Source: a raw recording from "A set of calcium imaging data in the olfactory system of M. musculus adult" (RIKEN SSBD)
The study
In vivo two-photon GCaMP imaging of the adult mouse olfactory system, from sensory neurons to mitral/tufted cells, comparing activity during nasal airflow (natural breathing, artificial sniffing or continuous flow) and during odors at several dilutions.

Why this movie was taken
It is one trial of a series pairing two odors (guaiacol 1:1000, acetophenone 1:100) with periodic or continuous airflow. Here it is acetophenone 1:100 with periodic airflow, one artificial sniff per 0.6 s; odor, dilution and airflow are inferred from file labels (sniff period also from the series' signals). The structures are inferred to be mitral/tufted dendrites in glomeruli of the olfactory bulb; GCaMP variant not recorded. Both panels show the same 509 x 24 µm strip. Top: fluorescence (gray, gamma 0.8). Bottom: dF/F against the mean of 47-52 s: black no change, red +30%, yellow +80%, white +150% or more, blue -25%, cyan -50%; 4 µm blur, detector offset not subtracted. Frames are 0.106 s apart, each the mean of 3 scans, covering 47.0-68.8 s of a 76 s recording. Odor onset is not recorded; about 54 s is inferred from other trials of the series. No motion or bleaching correction, so shifts can mimic dF/F changes.

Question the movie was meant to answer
Does calcium along the strip change with sniffing or odor and, if so, where, when and in which direction?

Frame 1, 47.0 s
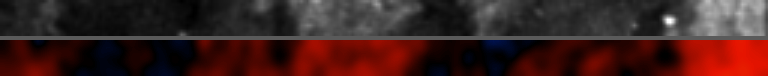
The strip crosses the glomerular layer of the olfactory bulb, where mitral and tufted cells spread their apical dendritic tufts. Each glomerulus pools axons from sensory neurons carrying one receptor type. Their glutamate release depolarizes the tufts, calcium enters and GCaMP brightens, while periglomerular and short-axon cell networks can restrain this drive. From other work, sensory neurons also respond to the mechanical push of airflow, so clean air alone can pace some glomeruli. The experiment asks how acetophenone, arriving on one artificial sniff every 0.6 s, alters that rhythm and which glomeruli it excites or suppresses.

Odor has probably not arrived yet, its onset being inferred at about 54 s, but the tufts are not uniformly at rest. Calcium stands roughly 30% or more above the 47-52 s mean in the bright neuropil at one end of the strip, and somewhat less in the broad, textured patch near the middle, both probably separate glomeruli. The dim tissue between them stays near its mean, with small patches slightly below. Tufts in these two glomeruli are therefore probably near the crest of a sniff-locked response, which their neighbours share weakly or not at all. One frame cannot show rhythm; a slow decline or tissue shift could look similar.

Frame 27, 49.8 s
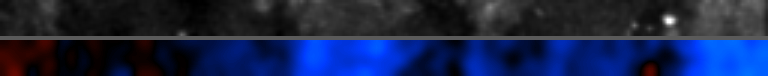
The tufts' calcium is cycling, as expected for airflow-paced glomeruli before the inferred odor onset. In the end glomerulus it falls from about 28% above the mean to 24% below within 0.3 s, and in the middle one from 15-20% above to about 23% below. Both refill by 47.6 s and crest again near 48.2, 48.8 and 49.4 s, before emptying at 49.8 s. Crests 0.6 s apart match the artificial sniff, and each trough is probably calcium clearing between bursts of sensory input, not necessarily inhibition.

The repeated recovery rules out slow decline as the main cause. Tissue shift is unlikely, since the bright spot beside the end glomerulus stays put and barely changes.

The neighbouring neuropil between the two follows at about half the swing, near 10-14% either way, while the opposite end of the strip follows little. At 48.4 s the middle glomerulus is raised but the end one is near its mean; at 49.3 s the end one is higher. The end glomerulus may therefore both fill and empty slightly earlier in the sniff.

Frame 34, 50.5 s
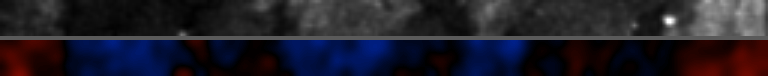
The tufts complete a full 0.6 s cycle, trough at 49.8 s to trough at 50.4 s, and this cycle strengthens the case that the two glomeruli keep slightly different sniff phases. The end glomerulus leads: its calcium starts recovering by 49.9 s, while the middle one has hardly moved, and reaches about 26% above the mean at 50.0 s. The middle one peaks a frame later, at about 20%, and is still raised at 50.2 s when the end one is back at its mean. At 50.5 s the end glomerulus is again above its mean while the middle one is still below. Averaged over the cycles so far, the lead is only about 0.04-0.05 s, less than half a frame.

Different airflow latencies of their sensory neurons, or different local inhibition, could each produce this order. The neuropil between them is not uniform: the stretch beside the end glomerulus keeps nearly its timing, whereas the patch nearer the middle one crests about 0.1 s after the end.

At the far edge of the opposite end calcium is slightly raised at both troughs and near its mean at 50.0 s, so this edge may follow weakly in shifted phase, though the change is close to noise. The broad stretch inside it barely cycles.

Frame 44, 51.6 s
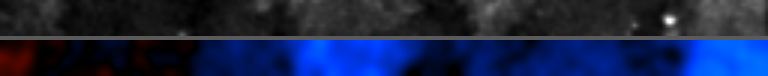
The tufts run through two more sniff cycles without any change in their pattern, so the odor has probably still not arrived. In the middle and end glomeruli calcium crests near 50.6-50.7 and 51.2 s at roughly 20-25% above the mean, and falls about 20-25% below it near 51.0 s and 25-30% below at 51.6 s.

The end glomerulus keeps its small lead. At 50.5 s it is already raised while the middle one is low, and at 50.8 s it has dropped below its mean while the middle one is still above. An earlier rise as well as an earlier fall argues for an earlier burst of input rather than only faster calcium clearance.

The neuropil between them stays divided. At 50.8 s the patch nearer the middle glomerulus remains raised, by about 12%, whereas the dim stretch beside the end glomerulus has already fallen below its mean, so they probably belong to different glomeruli.

At the far edge of the opposite end, calcium is slightly raised at the 51.6 s trough but not at 51.0 s, so antiphase remains unproven.

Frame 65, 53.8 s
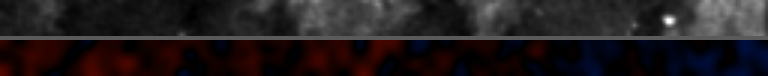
The tufts are still being paced by airflow, with no clear odor response as the inferred onset approaches. The middle and end glomeruli crest at about 20-25% above the mean near 51.9 and 53.0 s and fall 20-32% below it at 51.6, 52.7 and 53.3 s, so the swing is as large as before.

The end glomerulus keeps its lead. At 52.3 s it is already raised while the middle one is still slightly low, and the patch beyond the middle one is lowest, suggesting that its input arrives last. The weak, mixed map at 53.8 s fits the falling phase, with the end glomerulus already slightly below its mean and the middle one slightly above; the same order appeared at 50.8 s, five cycles earlier.

At the far edge of the opposite end, calcium is about 5-6% above its mean at all three troughs and slightly below at both crests, so a weak shifted phase there is possible. The broad stretch inside the edge does not share it: it swings only about 3% and seems to trail the end glomerulus by about 0.15 s, a quarter cycle rather than a half. Later sensory input or lateral inhibition could explain either. The faint rise at 53.8 s is too small to attribute to acetophenone.

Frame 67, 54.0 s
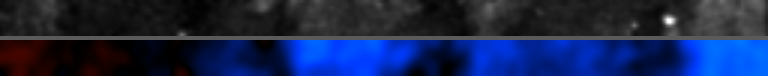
Calcium drains from the tufts in the falling half of another sniff cycle. The end glomerulus drops from just below its mean to about 31% below it in 0.2 s, mostly in the first 0.1 s. The middle glomerulus starts slightly above its mean and reaches about 26% below, so the end one still leads. The bright spot stays put, arguing against tissue shift.

The previous trough was at 53.3 s, so this one is on time or about a frame late, and it is no deeper than the earlier ones. That fits calcium clearing between bursts of input. Onset of odor suppression near the inferred 54 s is possible, but only a missing or weaker next crest would support it.

The far edge of the opposite end stays about 4-5% above its mean throughout the fall, as it did at 53.8 s, while the stretch inside it returns to its mean. That is too small to separate late, weak input from true antiphase.

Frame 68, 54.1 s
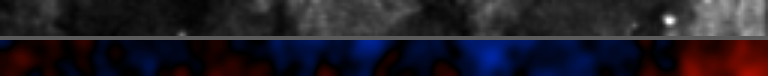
A new burst of input is refilling the tufts with calcium, on schedule for a sniff. The end glomerulus swings from about 31% below its mean to roughly 11% above it within one 0.1 s frame, while the middle one recovers only from about 26% below to slightly below. The order matches 52.3 s, three cycles earlier, when the values were nearly the same, so the end glomerulus's lead persists. Such an abrupt rise fits synchronous glutamate release from its sensory axons, with calcium influx outrunning clearance.

This prompt recovery weighs against suppression in the end glomerulus beginning at 54.0 s. For the middle one, the coming crest must decide. Nothing here exceeds the earlier sniff-locked range, so acetophenone has no visible effect yet.

The patch beyond the middle glomerulus is lowest, at about 10% below its mean, consistent with later input. The opposite end changes by only 1-2%, which is within noise.

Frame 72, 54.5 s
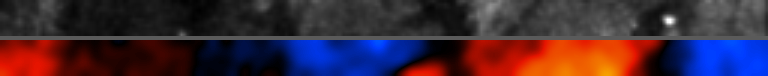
Acetophenone has probably reached the sensory neurons. In a single 0.1 s frame, calcium in the tufts of the dim stretch beside the end glomerulus jumps from just below its mean to about 45-55% above it, beyond anything airflow evoked earlier. The patch between this stretch and the middle glomerulus, the far edge of the opposite end and a small focus bordering the middle glomerulus rise about 20-30%. The stretch brightens in raw fluorescence while the bright spot stays put, so this is not tissue shift.

The airflow response ran normally first: both paced glomeruli crested near 54.2 s and the end one fell first, which rules out suppression starting at 54.0 s. They are now about 24% and 18% below their means, within the usual trough range, so inhibition is not yet shown.

The odor-excited tufts fire as the paced ones empty, roughly 0.4 s after the airflow burst began. Odor binding and transduction may be slower than mechanical drive, or acetophenone may have arrived late in the sniff. The sharp borders suggest separate glomeruli with different receptors. Recurrence on the next sniff would confirm this.

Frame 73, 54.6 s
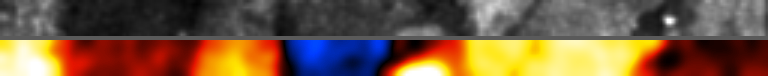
Acetophenone is recruiting more glomeruli, so the odor reading now looks secure without waiting for the next sniff. Calcium in the dim stretch beside the end glomerulus climbs to roughly 110% above its mean, and the patch between it and the middle glomerulus follows to about 90%. The opposite end's far edge and the focus by the middle glomerulus overtake them, reaching about 120-150% or more. On the other side of the middle glomerulus a patch that was flat or slightly low one frame ago jumps to about 60-75%. This staggered order probably reflects receptors with different acetophenone sensitivity, the less sensitive needing more odor or time. The weaker rise along the rest of the opposite end, near 18%, could be real input or out-of-focus glow.

The middle glomerulus alone stays about 15-25% below its mean, no deeper than an airflow trough, so inhibition remains unproven. The end glomerulus recovers from about 24% below to about 10% above its mean, roughly a frame early, which could be its usual lead with some added odor drive.

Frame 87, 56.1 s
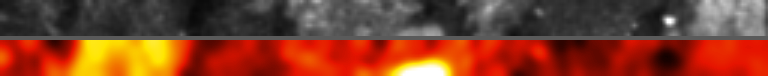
Acetophenone now drives two kinds of response. In the far edge, the dim stretch and the patch between that stretch and the middle glomerulus, tuft calcium barely follows the sniffs and fades from about 105-135% above the mean to 15-25% in 1.5 s. The rest of the opposite end instead pulses, reaching 65-85% near 54.9, 55.5 and 56.1 s and falling to 24-28% at 55.1 and 55.9 s, so its weak early rise was real input. The focus beside the middle glomerulus pulses too, between about 60% and 130% or more, cresting with the end glomerulus.

Because this pulsing persists, odor is still arriving. The fading tufts were among the earliest recruited, so simple odor clearance fits poorly; strongly driven sensory neurons may be adapting, or inhibition of their terminals building up. In other mouse work, glutamate input to some glomeruli changed from steady sniff-by-sniff release to strongly adapting release as concentration rose (PMC8059884).

The middle glomerulus is excited only briefly: it crests at 60% and 77% at 54.9 and 55.5 s, then about 32% at 56.1 s, with troughs near its mean. Its outer flank fades in the same way. The end glomerulus keeps cycling to about 25% below its mean and still leads, but its crests grow from 34% to 40% and 48%, so odor probably adds to its airflow drive.

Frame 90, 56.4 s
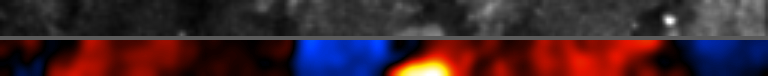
The paced tufts empty of calcium after the last airflow burst, while some odor-driven tufts hold or regain theirs. The end glomerulus leads as before: it drops from about 30% above its mean to near zero in one frame, bottoms about 20% below at 56.3 s, and is already recovering at 56.4 s, when the middle one has sunk to about 18% below. That middle trough is back near the airflow range, so odor excitation there is probably weakening or confined to the crest.

The pulsing tufts of the opposite end fall from about 67% to 15%, on schedule with their earlier troughs. The far edge is now near its mean, and the patch between the middle glomerulus and the dim stretch sinks from about 26% to 11%, both still fading.

The dim stretch beside the end glomerulus moves the other way, rising from about 16% to 23%. It therefore follows the sniff weakly, cresting late, as at odor onset, so slower odor-driven input is likely, with release from inhibition an alternative. The focus dips to about 70% on average at 56.3 s and is rising again at 56.4 s, its core still above 100%, so each sniff renews its drive before its calcium has cleared.

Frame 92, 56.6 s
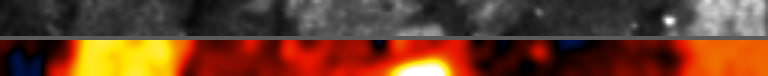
A new sniff refills most tufts with calcium, and odor-driven and airflow-paced glomeruli now rise together. The end glomerulus leads, going from about 10% below its mean to 41% above in 0.1 s, then reaching 47%. The middle one is still slightly low at 56.5 s and reaches about 22% a frame later. The end glomerulus's crest exceeds its pre-odor range of about 28% for a second full cycle, which strengthens the case that acetophenone adds to its airflow drive. In a trial with the same odor under continuous airflow, this glomerulus is not paced beforehand yet pulses strongly once odor arrives, so it does respond to acetophenone.

The pulsing tufts of the opposite end climb from about 15% to 75% over two frames, on schedule and as strong as before, so odor is still arriving with each sniff. The core of the focus beside the middle glomerulus climbs back to about 140% or more, favoring renewed input over slow clearance alone.

The dim stretch beside the end glomerulus falls from about 23% to 6%, parts of it near its mean. This supports its shifted phase; late input or inhibition during the others' burst could explain it. The far edge and the patch beyond the middle glomerulus stay near their means despite the new sniff, consistent with adaptation or presynaptic inhibition.

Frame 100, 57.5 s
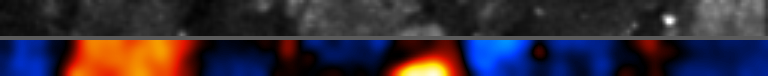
The patch beyond the middle glomerulus, which acetophenone excited to about 105% at 54.7 s, has now faded through its mean and on below it. Its tuft calcium slides from about 5% above the mean at 56.6 s to 13% below at 56.9 s and about 25% below by 57.4-57.5 s, deepest at its core. A sniff refills its neighbours at 57.2-57.4 s but not this patch, which before odor crested just after the middle glomerulus. Calcium clearing between bursts therefore no longer explains the fall. Because the same tufts were first driven hard, adaptation or reduced release of their own sensory input is at least as likely as lateral inhibition.

The far edge, which faded from an even stronger response, also stays about 10-15% below its mean through that sniff. The dim stretch drops to about 8% below by 57.4 s without its late rise at 57.5 s. Both may be undershooting after strong drive.

The opposite end's pulsing tufts still reach 75-80%, and the focus dips and recovers, so odor input persists. The end glomerulus again crests near 47%, supporting added excitation, whereas the middle one returns to its airflow range.

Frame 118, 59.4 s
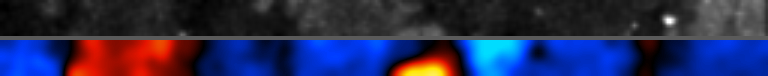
The loss of calcium in the patch beyond the middle glomerulus now looks real and lasting. Sniffs crest in its neighbours at 57.8, 58.4 and 59.0 s, yet calcium in these tufts keeps sinking, from about 26% to 40% below the mean, with its core near 50%. That is well below the 10-20% airflow troughs it showed before odor, so tonic calcium as well as sniff-driven calcium has probably fallen. Bleaching or tissue shift fits poorly, because neighbouring crests persist, the bright spot stays put, and a repeat of this trial begins with the patch largely bright again and follows the same course.

The dim stretch also sinks to about 19% below and loses its late rise, while the far edge stays about 15-23% low through each sniff. These three are the glomeruli that responded hard and then faded, so exhausted or adapted sensory input is a likely common cause. In other mouse work, calcium suppression in mitral/tufted tufts was nearly always matched by less glutamate input (PMC8059884), which favors lost sensory release over direct lateral inhibition, but nothing here reports the input itself.

Acetophenone still arrives: the opposite end's pulsing tufts reach about 70-75% each sniff, and the focus swings between about 60% and 120%, more at its core. The end glomerulus still crests near 50%, whereas the middle one shows only airflow-sized swings.

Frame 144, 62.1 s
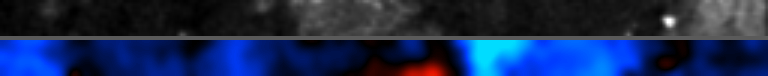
Acetophenone delivery has probably ended. The opposite end's pulsing tufts still reach about 71% at 59.7 s and 63% at 60.3 s, then collapse to near the mean by 60.8 s and sit about 5-10% below it afterwards, without another odor-sized pulse. After so many nearly equal cycles, such an abrupt stop fits odor withdrawal better than adaptation.

The paced glomeruli falter at the same moment. The end glomerulus skips the crest due at 60.8 s, staying about 32% below its mean, troughs 47% below at 61.2 s, and then crests only to 8% below at 61.4 s and 5% above at 62.0 s. Sensory neurons still adapted by odor, or a wave of inhibition at its removal, could briefly weaken airflow drive.

The focus beside the middle glomerulus drops to about 6% by 61.0 s, yet pulses again at 61.2, 61.7 and, more weakly, at the next sniff interval's start near 62.1 s it is low. Its peaks, up to 87% on average, now fall in the end glomerulus's troughs, whereas during odor the two crested together. A half-cycle reversal is hard to explain by residual odor alone; a rebound between airflow bursts is an alternative.

The patch beyond the middle glomerulus stays about 42% below its mean, and the dim stretch and far edge about 26-29%, so lost input or inhibition outlasts the excitation.

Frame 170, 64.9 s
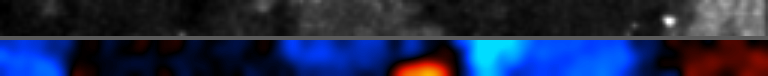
Airflow pacing is returning while acetophenone's suppression persists. Successive crests of the end glomerulus climb from about 5% above the mean at 62.0 s to 10, 18 and 20% by 63.8 s, and its troughs become shallower, so its sensory drive is recovering. The middle one recovers less: its crests rise from about 4% below to only 2-7% above. The opposite end drifts back from about 9% below to within a few percent of its mean, with no odor-sized pulse at any phase, supporting odor withdrawal.

The focus beside the middle glomerulus pulses with every sniff, peaking at about 65-80% and more at its core, and falling to 13-20% between. Each peak comes as the end glomerulus troughs, half a cycle from where both crested during odor. In a trial with the same odor under continuous airflow, this focus falls silent when the odor ends. The pulses here therefore probably depend on the rhythm of airflow, perhaps by release from inhibition or a late sensory burst, rather than on lingering odor alone. The outer flank of the middle glomerulus begins to cycle weakly in the same reversed phase.

The patch beyond the middle glomerulus stays about 42% low, and the dim stretch and far edge 26-30%. Suppression barely eases, suggesting slowly recovering tonic input or slow inhibition.

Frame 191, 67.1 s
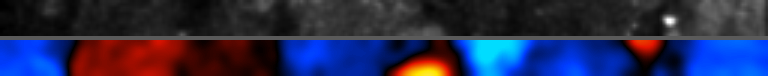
Airflow again paces the end glomerulus at close to pre-odor strength: its calcium swings from about 25-29% above its mean at the 65.0-66.8 s crests to 28% below at 67.1 s. The middle one also recovers, though its crests reach only 12-17%. The end one still leads, already raised at 64.9 and 66.7 s while the middle one is low. Sensory drive to both has therefore largely recovered.

The tufts of the opposite end that pulsed with odor now cycle half a sniff away from the paced glomeruli, reaching about 17% at 67.1 s as those empty and lying near their mean at the 65.6 s crest. During odor they crested only about 0.1 s after the end glomerulus, so their phase has reversed, like that of the focus. A small patch beside the bright spot joins, with pulses growing from about 10% to 30-34% early in the same falling phase. Before odor it followed the end glomerulus closely. Later airflow input or inhibition during the others' burst are both possible.

The focus still pulses in reversed phase but its peaks shrink from about 70% to 52%. The patch beyond the middle glomerulus stays about 42% low and the far edge 25%; the dim stretch starts to ease between the airflow crests, to 23% below at 65.9 s and 18% at 67.1 s. Suppression that outlasts the recovery of pacing suggests local inhibition or input loss rather than a bulb-wide change.

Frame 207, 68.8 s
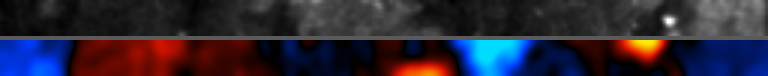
The dim stretch beside the end glomerulus is regaining a sniff rhythm. Its tufts stay about 20-26% below their mean when the paced glomeruli crest at 67.4, 68.0 and 68.6 s, but rise to 14% below at 67.7 s and to near the mean at 68.3 and 68.8 s, brightening in raw fluorescence too. Before odor this stretch crested almost with the end glomerulus; now it crests about half a sniff away, so its rhythm returns in reversed phase. Sensory input may be recovering first in the intervals between airflow bursts, or inhibition may be easing there first.

The small patch beside the bright spot pulses at nearly the same phase, its crests growing from about 37% to 53-60% and its core to about 80%, so it may belong to this recovering circuit. Residual odor explains growth poorly, whereas the focus's peaks shrink to about 45%.

The end glomerulus crests at 67.4, 68.0 and 68.6 s, and the opposite end's tufts peak between, at 12-15%, confirming a shifted phase there too. Only the patch beyond the middle glomerulus remains about 42% low, with its core 50% low or lower and without visible pacing, and the far edge barely recovers, so suppression outlasts odor locally by about 8 s.

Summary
Sensory axons carrying one receptor type converge on each glomerulus, where their glutamate release raises calcium in mitral/tufted dendritic tufts and local interneurons restrain it. Before odor (47.0-54.2 s), airflow alone paced the end and middle glomeruli every 0.6 s, between roughly 20-28% above and 20-32% below their mean, with the end one leading by about 0.04 s. Acetophenone probably reached the sensory neurons by 54.5 s. By 54.8 s, calcium in the dim stretch, far edge, focus and the patch beyond the middle glomerulus had risen about 105-135% or more. All of these but the focus faded to near their means by about 57 s and then sank below, the patch to 40% below by 59.4 s. The opposite end's tufts and the focus instead pulsed with each sniff until about 60.3 s, while the end glomerulus's crests grew to about 50%. Odor drive collapsed by 60.8 s, when the end glomerulus skipped a crest. Airflow pacing largely recovered there by 67.1 s, but several regions came back cycling in reversed phase, and the patch stayed low to the end.

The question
Yes: calcium changes with both sniffing and odor, differently in each glomerulus. Sniff-locked rises and falls dominate the end and middle glomeruli (crest at 47.0 s, falling phase at 53.8 s, about eleven cycles later). Odor excitation appears at 54.5-54.6 s and persists as pulses at the opposite end and focus (56.1 s). Decreases follow excitation in the patch beyond the middle glomerulus, the far edge and the dim stretch (57.5-59.4 s); the first two persist at 68.8 s. A repeat trial reproduces this sequence, starting with the patch's brightness largely restored, and guaiacol trials lack the far edge's excitation and loss, so focus drift or bleaching is an unlikely cause. The movie answers where and in which direction clearly, but when only partly, because odor onset and offset are inferred and no blank was examined. Uncorrected detector offset makes percentages approximate.

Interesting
First, the three regions that lose calcium longest are ones acetophenone first drove hardest, and the loss outlasts odor by about 8 s in the patch and far edge. Adapted sensory neurons or suppressed release at their terminals could explain this better than inhibition from neighbours: in other mouse work, tuft suppression was nearly always matched by reduced glutamate input (PMC8059884), and glomerular habituation after long odor exposure was traced to the sensory neurons (PMC4585128). I am confident in the sequence, less in its cause. Imaging sensory axons or glutamate across dilutions, with GABA-B blockade, would test it.

Second, after odor the focus, the opposite end's tufts, the dim stretch and a small patch beside the bright spot cycle 0.2-0.3 s away from the end glomerulus, although they crested closer to it before or during odor. In a continuous-airflow trial with the same odor, the focus goes quiet and the small patch shows no such growing pulses, so the reversed rhythm probably needs airflow pulses. Recovery between bursts, release from inhibition or late sensory input could each produce it. The phase change repeats in a second trial; its mechanism is a guess. Varying the sniff period after odor would separate a fixed delay from a true reversal.

Third, glomeruli keep different sniff phases even in clean air: the end leads the middle by about 0.04 s and the patch beyond it by about 0.08 s. Airflow latency or local inhibition could set this order, which might help encode odor timing. The lead repeats on nearly every cycle, though it is shorter than one frame. Faster scanning would measure it properly.

